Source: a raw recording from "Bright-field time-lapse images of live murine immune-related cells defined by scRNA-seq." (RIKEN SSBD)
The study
The depositors filmed single live mouse cells, isolated each with an automated cell picker and profiled it by single-cell RNA sequencing, which gave its type. One set covers three cell lines (T cell, leukemia, hematopoietic progenitor); the other covers primary CD4+ T, CD8+ T and B cells from blood.

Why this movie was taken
It is one of many recordings in a collection linking bright-field movies to sequencing-defined cell types, and was not chosen for a particular event. It shows one cell assigned to the leukemia line; the three lines were apparently imaged as a mixture (inferred from the file name). Greyscale transmitted light, Nikon Ti2-E, 20x objective, one focal plane; brightness is optical contrast and depends on focus, not a reporter. 30 frames, 1 min apart, 0 to 29 min. The field is a 32 x 32 µm crop, enlarged 4x to 0.08 µm per pixel, so fine detail is limited. Contrast is fixed; no frames were dropped or averaged. The crop appears re-centred on the cell in each frame, so travel across the dish cannot be read. No treatment is recorded; medium, temperature and substrate are unknown.

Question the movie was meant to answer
What do the outline, surface and interior texture of this cell look like over 29 min, and do they change?

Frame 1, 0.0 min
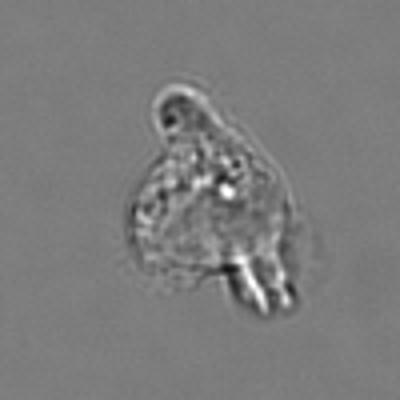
This is one live mouse leukemia cell, typed by RNA sequencing after filming. In cells of this kind, a thin actomyosin cortex under the membrane sets the shape: actin assembly pushes protrusions out, myosin II contraction pulls the surface in, and pressure can inflate blebs where membrane lifts off the cortex. The nucleus fills much of a leukemic blast, squeezing organelles into the remaining cytoplasm. With no label or treatment, the movie probes how this cortex and interior behave unprovoked over half an hour.

The cell starts out strongly asymmetric rather than resting as a sphere. Its body is about 13 µm across, and it carries a blunt, smooth-edged lobe about 4 µm wide at one end and two stiff-looking, narrow projections at the opposite end. The lobe is clear of granules except for one dark inclusion about 1 µm across near its edge, so it already holds some cell contents. It could be a bleb, a pseudopod or a trailing uropod; the projections may be folded ruffles or retraction fibres holding the substrate. One frame cannot say which end leads. Granules and vesicles, including one highly refractile body that may be a lipid droplet, crowd between the lobe and a smoother region that is probably the nucleus. The continuous outline and structured interior suggest a live, intact cell, with no clear sign of death.

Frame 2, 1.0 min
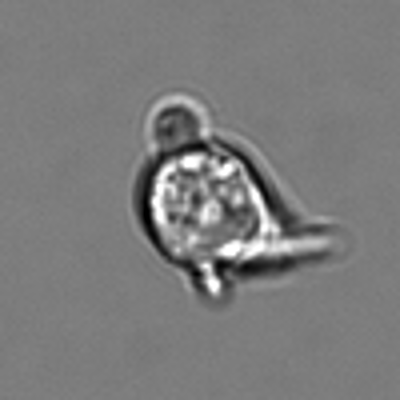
The cell has pulled itself in and rounded up within one minute. Its body shrinks from about 13 to 10 µm across, and its edge becomes a strong, continuous refractile rim, as expected if a spread cell draws up into a thicker one. Myosin II contraction of the cortex, with loosened adhesion, would do this quickly; height is not measured, so true volume loss is not shown, and a focus shift may exaggerate the rim.

The lobe stays at its end as a smooth dome about 4.5 µm wide, as broad at its base as across its middle, and the body's dark rim now marks its boundary sharply. It remains poor in granules, with the dark inclusion reduced to a faint spot. A bleb filled by pressure from the contracting body would look like this, but a uropod knob is equally possible. Opposite it, the paired projections have given way to a short peg and a roughly 6 µm process pointing sideways. These may be the old ones swung apart or new ones; a minute's gap cannot tell. Granules now fill most of the rounded profile, hiding the smooth, probably nuclear region.

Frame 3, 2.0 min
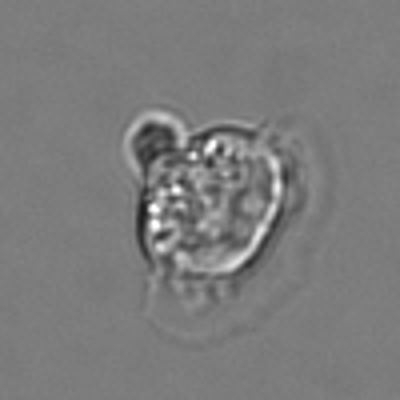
The cell has re-spread, laying out a thin, fan-shaped lamella along the side opposite the lobe. This veil reaches about 4–6 µm past the body, has a smooth curved margin and excludes granules, as expected of a sheet filled with branched, Arp2/3-built actin. Such a reach within a minute is plausible for leukocyte actin assembly, but the two stiff projections are gone from the same side, so the sheet may partly be their membrane unfolding and settling flat. That makes them more likely ruffles or folded lamella than retraction fibres. The body widens to about 12 µm and its heavy refractile rim weakens, consistent with flattening, though focus may contribute.

The lobe persists at the opposite pole. A bleb usually retracts within a minute or two, so I now lean toward a uropod and a front–rear polarity, with the lamella as front. Granules cluster toward the lobe side; the smoother, probably nuclear region lies nearer the lamella, an arrangement common in migrating leukocytes. Actual travel cannot be read here.

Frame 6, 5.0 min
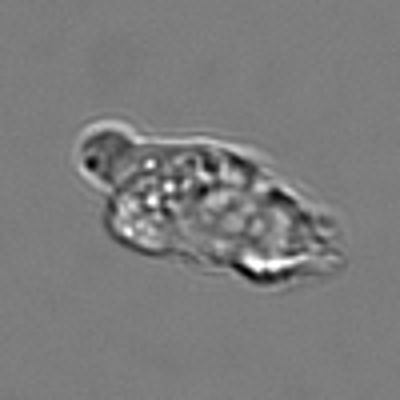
The cell converts a broad, sideways-spread shape into a long, narrow one. Over the first two minutes its lamella shrinks to patchy remnants while the body widens across the lobe axis, granules spreading along its lobe-facing side. Within the last minute the flanks draw in and the cell stretches along the lobe axis to about 22 µm. Myosin II squeezing the sides while the opposite end protrudes or stays anchored would explain this.

The lobe survives throughout, strengthening the uropod reading over a simple bleb. A dark inclusion stands out again near its outer edge, where one lay at the start, so the lobe holds more than clear cytosol; whether it is the same body cannot be told, because it was not distinct at 2 min and focus affects such contrast. Granules crowd behind a mottled, probably nuclear region, and the far end carries short, pointed projections beside a strongly refractile flank, probably a thick fold.

This resembles the starting shape, so the fan was a transient front, not a stable one. The layout suggests front–rear polarity, but without travel, a stretched, anchored cell remains possible.

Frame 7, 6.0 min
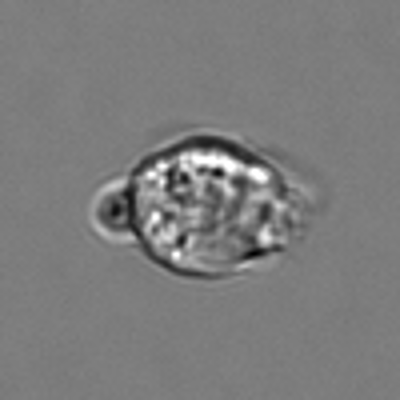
The cell has contracted along its long axis, undoing the stretch of the previous minute. Its overall length drops from about 22 to 18 µm, while the main body becomes a compact oval about 12 µm across, with a smooth, strongly refractile edge. Cortical myosin II pulling the far end in, with weakened grip there, would explain this speed. The pointed projections have collapsed into a short, faint ruffled fringe, so that end was not firmly anchored; the thickened rim probably means a taller cell, though focus may add to it.

The lobe again survives, still carrying a dark inclusion, and now meets the body at a sharp boundary. Its persistence through another contraction favours a lasting uropod-like knob over a short-lived bleb. Granules are now scattered toward the periphery, and the probable nucleus is harder to separate from them.

This repeats the rounding of the first minute, suggesting alternating extension and contraction, but two episodes do not establish a rhythm.

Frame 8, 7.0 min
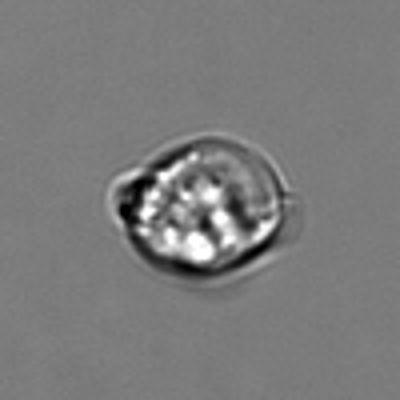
The cell carries its contraction further, and its lobe now barely projects. Overall length falls from about 18 to 14 µm while the body becomes nearly circular, about 11–12 µm wide, so shortening occurs at both ends. The lobe loses its clear separation and becomes a low, broad-based cap about 2 µm high, with its dark inclusion now overlying the body's dark rim. Contraction of the lobe's own cortex, pushing its contents back into the body, would explain this; so would the lobe tipping over or under the rounding body, which one focal plane shows only as shortening. The lobe may therefore be less fixed than I suggested: a uropod can shorten, a slowly retracting bleb is again plausible, and the lobe may simply be foreshortened.

At the opposite end, the ruffled fringe has dwindled to a faint, thin veil, and a smooth, granule-poor crescent now lies beneath a rounded edge. It may be the nucleus pressed against the cortex, or clear cytoplasm in a broad bulge. Granules crowd toward the lobe and one flank, restoring the front–rear layout, though their greater brightness may partly reflect focus.

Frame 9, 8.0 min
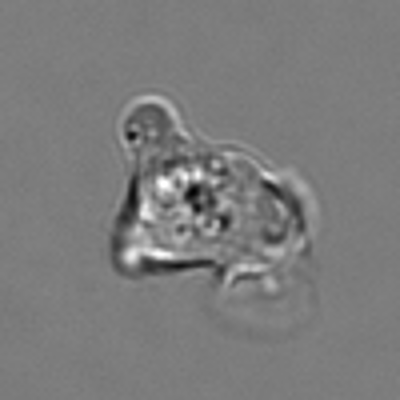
The cell ends its contraction and re-extends in several directions within a minute, so the rounded state was again brief. A thin, granule-free lamella reaches about 6 µm beyond the body, roughly opposite the lobe. Branched-actin assembly could build it this fast, though unfolding of the earlier veil may contribute. The thick, refractile fold at its base is probably ruffled membrane.

The lobe has re-formed as a rounded knob about 4–5 µm wide, again holding a dark inclusion. This weakens my slowly retracting bleb reading: a uropod-like region that shortens and re-extends fits better, although a new bleb at the same site remains possible. A second, thick corner now projects from the lobe side, and the slightly concave edges flanking it suggest cortex pulled between protruding or attached points rather than inflated by pressure.

Granules cluster centrally and toward the lobe, while the smoother, mottled, probably nuclear region lies toward the lamella. Their weaker brightness fits a flatter cell, but focus may contribute.

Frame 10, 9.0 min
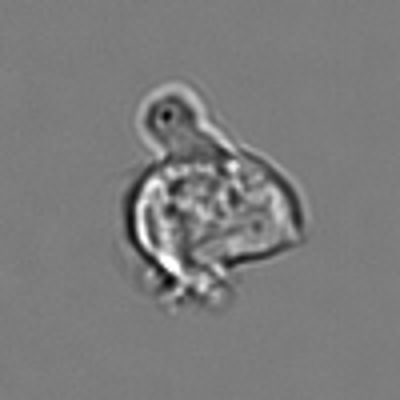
The cell withdraws its lamella and one corner while its lobe lengthens, so contraction and extension again coexist in different regions. The broad sheet is gone, and a crumpled cluster of small ruffles about 7 µm wide now lies opposite the lobe, nearer the former corner. The sheet probably lifted and folded back as its adhesion weakened, though new ruffling at a fresh site would look similar. The concave flank beside that corner has become a smooth, convex, strongly refractile edge, as expected if the corner let go and the cortex rounded up under pressure. A small pointed tip remains near the old lamella's side, perhaps a last attachment.

The lobe now stands about 6 µm out on a broad neck, carrying its dark inclusion. Granules line up across the neck's base but largely stay out, suggesting a partition, perhaps cortical actin, or simply crowding. That keeps both uropod and pressure-filled bleb possible. Granules now fill more of the body, leaving a smoother, possibly nuclear area near the pointed tip.

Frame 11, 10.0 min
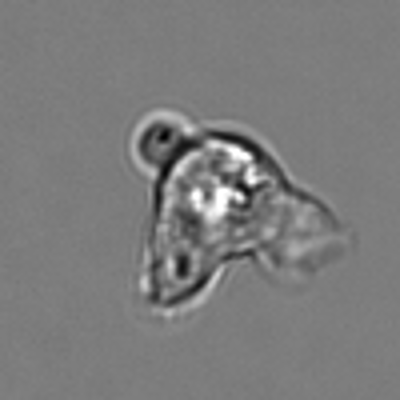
The cell now pushes out two competing fronts on the side away from its lobe. Where the crumpled ruffles sat, a blunt, cytoplasm-filled pseudopod about 5 µm wide has advanced, carrying a dark inclusion, probably a vacuole or granule. From the pointed tip, a broader, granule-poor extension has spread, thinning to a faint-edged lamella. Separate zones of branched-actin assembly could drive both, and the concave edge between them suggests cortex under tension. The tip was therefore probably not a fading last attachment, as I suggested, but a place where protrusion could restart.

The lobe shortens from about 6 to 3 µm and becomes a nearly spherical knob with its inclusion retained and its base sharply pinched. Local cortical contraction could close the neck and push cytoplasm back into the body. Repeated shortening at one pole still favours a uropod-like knob over a single bleb. Refractile granules bunch behind it, though focus may exaggerate their brightness, leaving the fronts smoother; the nucleus cannot be placed confidently.

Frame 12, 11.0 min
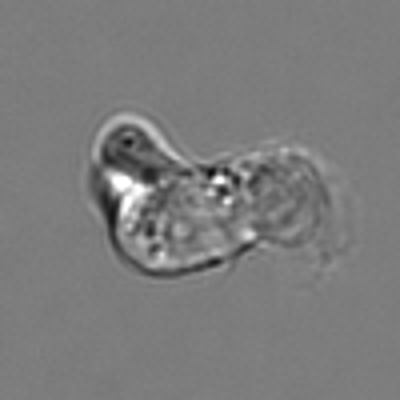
The cell settles last minute's competition between two fronts in favour of one. The blunt pseudopod is drawn back into a smooth, convex flank, and its dark inclusion is probably one of those now lying inside that flank. The other extension grows into a rounded, finely mottled front about 7 µm wide, with faint veils reaching 2–3 µm beyond it. Its curved internal lines suggest ruffles or folded membrane on a thin, actin-rich sheet. Competition for actin or membrane tension could make one front suppress the other, but neither is measured here.

The lobe widens at its base, losing its pinched neck while keeping its inclusion, so the body's cytoplasm has probably reopened into it. This again fits a changeable uropod-like pole better than a single bleb. The cell, now about 20 µm long, narrows behind the front. Granules split between the lobe's base and this waist, flanking a smoother region that may be the nucleus.

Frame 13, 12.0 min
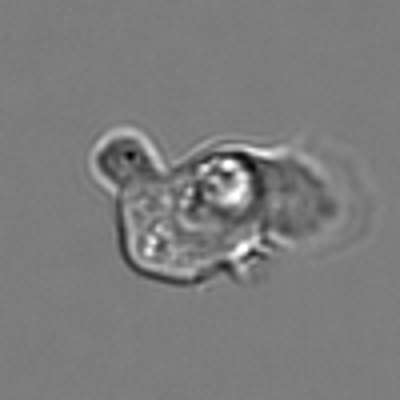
The cell holds its chosen front but seems to lift or thicken it, while cytoplasm and granules heap up just behind. The front loses its curved folds and becomes a smooth, granule-poor tongue; the faint concentric arcs around its tip could be a thin veil, but their even spacing also fits defocus around a raised edge, so further advance is uncertain. At its base, the opposite flank crumples into small ruffles, probably sheet membrane folding back.

The former waist now bulges outward around a granule-rich, strongly refractile mound about 4–5 µm across. It has probably gathered the granules already there and domed upward, focusing light like a lens; a large vacuole is possible. The bright patch at the lobe's base fades at the same time, so contraction may have shifted cytoplasm forward, though neither flow nor height is measured.

The lobe pinches again into a 4–5 µm knob with its inclusion inside, showing that its neck opens and closes repeatedly. The nucleus remains unplaced.

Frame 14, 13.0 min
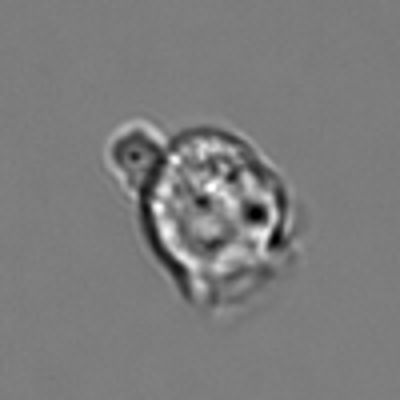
The cell abandons its chosen front and rounds up again, the third such contraction seen. The tongue has been drawn into a convex flank, leaving a body about 11 by 14 µm with a heavy rim. Cortical myosin II pulling in a weakly held front would explain this, and the rim suggests a thicker cell, though focus may add to it.

The withdrawal is not total: a thin, folded veil lies beside the former ruffles, and the neighbouring flank tapers to a corner. Those ruffles may have spread into a new sheet, or the old front may be collapsing there.

The refractile mound has dispersed, and bright granules now line the lobe-facing cortex and fill the adjoining side. A temporary granule-filled bulge therefore fits better than a large vacuole. A dark body nearly 2 µm wide near the former front may be a vacuole or lipid droplet, its contrast set by focus.

The lobe persists with its inclusion, sharply separated from the body, so this contraction has not emptied it.

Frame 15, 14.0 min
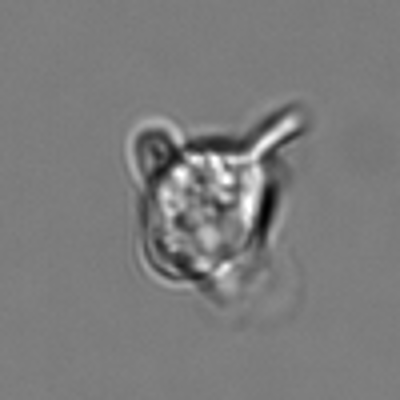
The cell keeps its body contracted while protruding at two separate places. A straight, rod-like projection about 5 µm long and 1 µm wide now rises from the flank that was smooth and convex a minute ago. Its strong refraction and the bright ridge running from its base along the cortex suggest a stiff, folded ruffle seen edge-on; a bundled-actin spike or a retraction fibre is also possible. The flat, slightly concave edge between it and the lobe suggests cortex under tension.

Opposite the lobe, the folded veil has spread into a very thin, round-edged sheet reaching about 4–5 µm. The ruffles there were therefore probably starting a new lamella, not only marking a collapsing front. The neighbouring tapered corner has rounded up.

The large dark body is no longer evident, weakening the vacuole or droplet reading: it may have left focus, or been an upright fold seen end-on. The lobe persists, narrower and with a less distinct inclusion.

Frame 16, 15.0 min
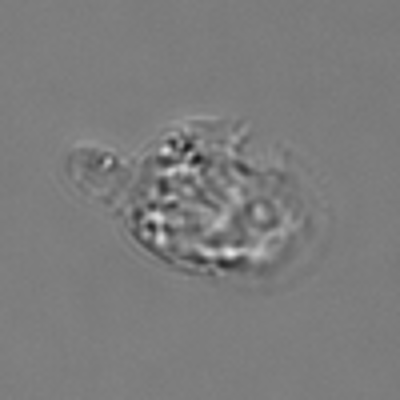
The cell spreads again and its lobe stretches out with it, ending the compact state. Tip to tip it lengthens from roughly 15 to 21 µm. The heavy refractile rim fades to a faint outline, but so does the lobe's bright edge, and the lobe's dark inclusion now appears mostly bright. A focus change across the whole cell therefore explains much of the lost contrast; the fading rim is weak evidence for relaxed cortical tension. The greater length, with a front in a new place, is better evidence that actin-driven spreading has resumed.

The thin sheet becomes a broad, granule-poor front opposite the lobe, with a ruffle-like ridge along one flank. The rod has shrunk to a faint, forked remnant near the margin, favouring a ruffle that folded down as membrane spread; a retracted spike is still possible.

The lobe looks about 5 µm wide on a narrow neck, though its blurred edge may exaggerate its size, and its inclusion lies on the neck side. Granules form two clusters on the lobe-facing side, restoring the front–rear layout, with a mottled, possibly nuclear region ahead of them. A ring about 2–3 µm wide near the front may be a vacuole or macropinosome, but a curled fold could look alike.

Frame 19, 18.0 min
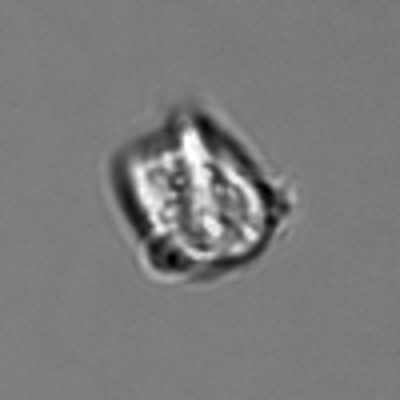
The cell shortens a fourth time and holds its body compact for the rest of the interval. Within the first minute its broad front draws back and overall length, lobe included, falls from about 21 to 17 µm, leaving a body near 11 by 13 µm. Cortical myosin II overcoming weak adhesion would explain this. The body's size then barely changes, but its rim turns heavy only in the last minute. Blunt rods sprout where the forked remnant lay, favouring sheet membrane gathered into folds, then dwindle to a crumpled tuft.

The lobe next swings about 85° around the body in two minutes, keeping its inclusion, while the ruffled fringe stays within about 15° of its place. The two therefore go from nearly opposite to only about 110° apart. Whole-cell pivoting does not fit; the lobe sliding along the cortex does, or its tip swinging beneath the body. By the end it projects only as a cap about 3–4 µm wide, as at 7 min, partly overlapping the body.

By then the flanks are straight between corners, suggesting cortical tension, and the heavy rim suggests a taller cell, though focus contributes. A long bright ridge crosses the body from a new peg, probably an upright membrane fold or a cleft; nothing yet shows division. The earlier ring cannot be followed.

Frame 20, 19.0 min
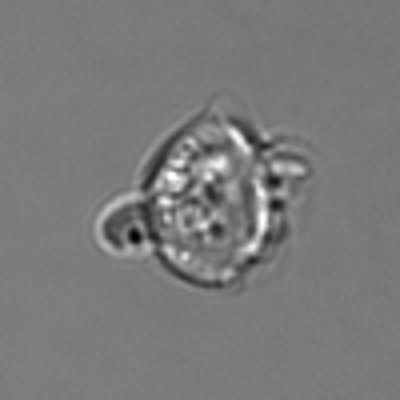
The cell breaks out of its fourth contraction by re-extending at both poles. The lobe swells from a low cap into a knob about 5 µm wide with a narrowed neck, keeping its inclusion, so it has again shortened and regrown at one site, as a uropod-like region could. It now stands nearly opposite the ruffles, having shifted around the body while they stayed on the same side. That favours movement along the cortex over whole-cell pivoting, though partial rotation is possible.

Opposite it, the crumpled tuft has broadened into a ruffled fringe about 8 µm long with a blunt finger, probably actin-driven membrane partly folded upright. The long internal ridge has vanished and the peg has shrunk to a faint tip, favouring a transient surface fold over a cleft. The lighter rim and clearer interior suggest flattening, though focus contributes. Granules line the lobe-facing side, leaving a smoother, possibly nuclear zone near the ruffles and restoring the front–rear layout.

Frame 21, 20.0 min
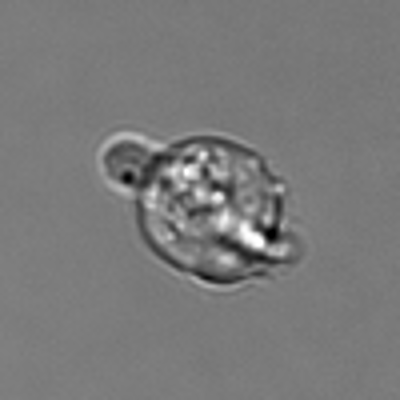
The cell rounds its body and gathers its ruffled front into one thick fold, but this is not a full contraction, because the lobe stays out. The body goes from about 10 by 14 µm to nearly 12 µm in both directions, and the pointed tip on its flank is absorbed. Cortical tension, probably from myosin II, would smooth the outline this way.

The broad fringe has collapsed, replaced by a bright ridge about 7 µm long running from inside the body to a blunt tip. This is probably ruffle membrane folded back over the cell; the dark line beside it could be a cleft, but the previous ridge vanished within a minute and nothing here indicates division.

The lobe keeps its inclusion and narrow neck. Lobe and front have turned the same way, by roughly similar amounts, so whole-cell pivoting now fits better than the lobe sliding alone. Granules still crowd toward the lobe, leaving a smoother, possibly nuclear zone near the front.

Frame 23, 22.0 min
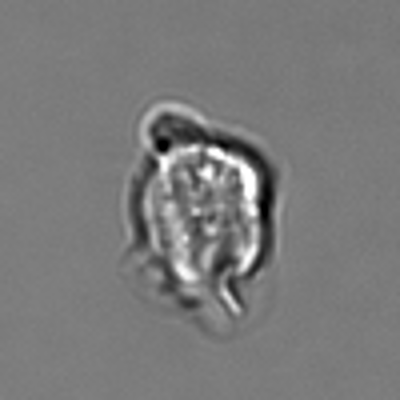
The cell tightens its body into a fifth contraction, then rebuilds a front before the body relaxes. In the first minute the thick fold no longer crosses the body, further weakening the cleft reading, though a bright thickening remains along the flank beside it. The body becomes a teardrop tapering to a small ruffled tuft opposite the lobe. Cortical myosin II could squeeze it this way while the tuft stays weakly attached.

In the second minute, the tuft gives way to a very thin, ruffled veil reaching about 3–4 µm, with a 3 µm rod beside it. Branched actin probably spreads the veil; the rod may be a fold or actin spike. As at 14 min, protrusion restarts while a heavy rim persists, suggesting separate control of front and body, although focus strengthens the rim.

The lobe flattens against the body, its inclusion at the junction, either because it shortens or because it tips over the body's edge. Over the two minutes lobe and front turn the same way by about 45° and 55°, the front steadily and the lobe mostly in the second minute, supporting whole-cell pivoting. Granules now spread throughout the profile, so the nucleus cannot be placed.

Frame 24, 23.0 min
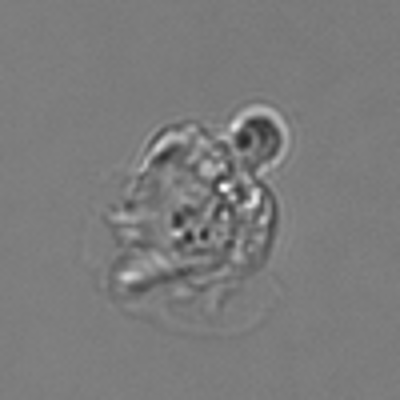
The cell ends its fifth contraction by spreading into an unusually wide front while its lobe swells out again. A very thin, granule-free lamella now wraps the side away from the lobe for roughly 15 µm and reaches about 4–5 µm past the body. Branched-actin assembly probably extends last minute's veil once cortical tension eases. The heavy rim has faded and the interior has cleared, as a flatter cell would look, though a focus change probably contributes. The rod has gone, and a thick fold about 8–9 µm long now lies at the lamella's base, probably lifted or gathered ruffle membrane.

The flattened cap becomes a round knob about 4–5 µm wide, keeping its inclusion, so the uropod-like pole has again shortened and regrown. It sits about 60° further around, while the front mainly broadens, so pivoting alone explains this poorly; lobe sliding again seems possible.

Refractile granules bunch behind the lobe. Three dark bodies, probably vesicles, lie mid-cell beside a smoother area that may be the nucleus.

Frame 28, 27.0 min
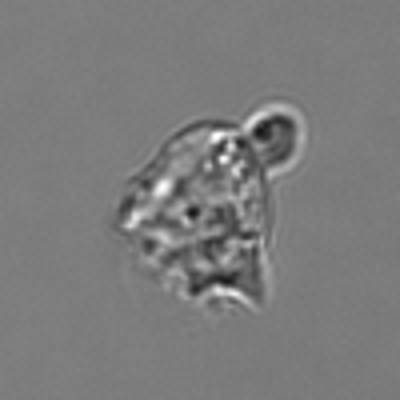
The cell repeatedly rebuilds its front while keeping its rear lobe extended, so the body changes without a full contraction like the earlier ones. Its wide lamella first gathers into ruffles opposite the lobe. A smooth bulge with a refractile rim then fills much of that side while ruffles shift to one flank, perhaps cortical pressure pushing cytoplasm outward where actin support is weaker. The body next narrows to about 11 µm beneath a thick, curved fold, then flattens into a wedge about 12 µm across. Straight flanks and a scalloped edge about 6 µm wide between two corners suggest tension between protruding or attached points.

The lobe stays 4–5 µm wide and keeps its inclusion near the neck. Before the final reshaping, its shoulders stretch smoothly into the body, favouring a continuous uropod-like extension over a stuck-on fragment; its base then narrows sharply. Granules remain mostly lobe-side. The three dark bodies cannot be tracked reliably, so vesicle movement and focus remain inseparable.

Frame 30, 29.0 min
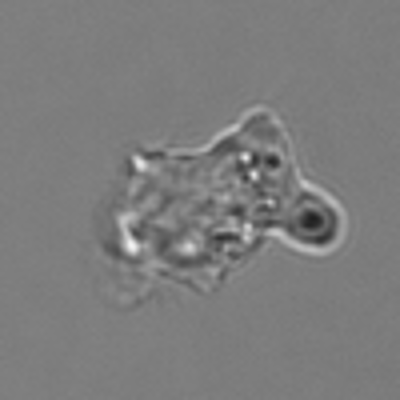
The cell first turns and regathers its front, then stretches along the lobe axis, ending still polarised and active. In the first minute, lobe and front shift the same way by roughly 50–65°, again favouring whole-cell pivoting. The scalloped edge gives way to thick folds with thin veils opposite the lobe, and a fine filament trails from a corner beside the lobe, probably a retraction fibre.

In the next minute, the cell lengthens to about 19 µm. The filament fades, and its corner becomes a blunt, granule-poor bulge. Its concave flanks suggest a tethered corner drawn out under tension, though a new protrusion is possible. A faint veil spreads from the ruffled front.

The lobe's outline now runs on without a notch into the flank of that bulge, supporting continuity with the body. Its inclusion has shifted to the lobe's centre, which shows that it can move inside the lobe but not that the neck is open to it. Granules stay lobe-side; a smoother region ahead is probably nuclear.

Over 29 minutes, outline and surface remodel each minute, while the lobe and, usually, the granule polarity persist. No division or death is evident; travel remains unknown.

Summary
This leukemia cell remodels continuously without any recorded treatment. Its behaviour fits two competing activities: branched actin pushing out thin sheets and ruffles, and cortical myosin II pulling the surface in; neither is labelled. The cell moved between extended shapes (0, 2, 5, 8, 15, 23 and 29 min) and compact ones (around 1, 6–7, 13, 16–18 and 20–22 min). The rim was usually heavy when the cell was compact, but at 16–17 min it was not. Fronts were short-lived: two competed at 10 min, one won at 11 min, and it was withdrawn by 13 min. After 23 min the front kept rebuilding, with only a partial compaction at 26 min.

A 4–5 µm lobe persisted, usually opposite the ruffles. Blebs typically retract within 1–2 min (PMC4632591), so half an hour at one pole fits a uropod-like rear better. The lobe looked flattened at 7, 18 and 22 min, either because it shortened or because it tipped over the body in projection. Granules usually gathered toward it, with a smoother, probably nuclear region ahead; in migrating T cells the microtubule-organizing centre likewise lies behind the nucleus, in the uropod (PMC2808253). Another cell assigned to the same line kept a similar necked knob for all 30 frames, mostly opposite ruffles, while a third stayed nearly round, so the lobe is not unique to this cell but not universal. No division or death was seen.

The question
The movie answers the question partly: clearly for outline and surface, less so for the interior. The outline is asymmetric and changes every minute, from lobed and extended (0, 12 and 29 min) to compact (7 min). The surface alternates between a smooth, refractile edge (7 min) and folds, ruffles or thin veils (0, 19 and 29 min), while the lobe stays smooth-edged. The interior is granular and usually polarised toward the lobe (0, 19 and 29 min), but its brightness and clarity change with cell thickness and focus, most plainly at 15 min, when the whole cell lost contrast. Granule movement and nuclear position therefore remain uncertain. One unlabelled focal plane cannot measure height or volume, and re-centring hides migration.

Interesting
1. One dark inclusion about 1 µm across is visible in the lobe in nearly every frame; it is faint at 1 min, unresolved at 2 min and mostly bright at the defocused 15 min. It lies near the outer edge early on, mid-lobe around 9–16 min, toward the neck for most of 19–27 min and centrally at 29 min. A lasting organelle, such as a vesicle or lipid droplet, is probably held in a uropod-like rear; confidence that it is one body is moderate. Lysosome, lipid and mitochondrial dyes, with ezrin or CD44 as uropod markers, would test this.

2. The tightest or heaviest-rimmed moments fall near 1, 7, 13, 18 and 22 min, 4–6 min apart, with a weaker one at 26 min. This could reflect an excitable Rho–myosin circuit, but optical contrast over the 30 frames shows no periodicity beyond chance, so a rhythm is not supported. Longer, faster movies with a RhoA or myosin reporter, with and without ROCK inhibition, would test it.

3. The lobe's direction changes greatly, sometimes with the front (20, 22, 26 and 28 min) and sometimes largely without it (17–19, 23 and 27 min). Between 16 and 18 min it swung about 85° while the ruffles hardly moved. Whole-cell pivoting and sliding along the cortex may both occur; confidence is high that direction changes, low on mechanism. Nuclear and membrane labels in uncropped 3D movies would separate them.

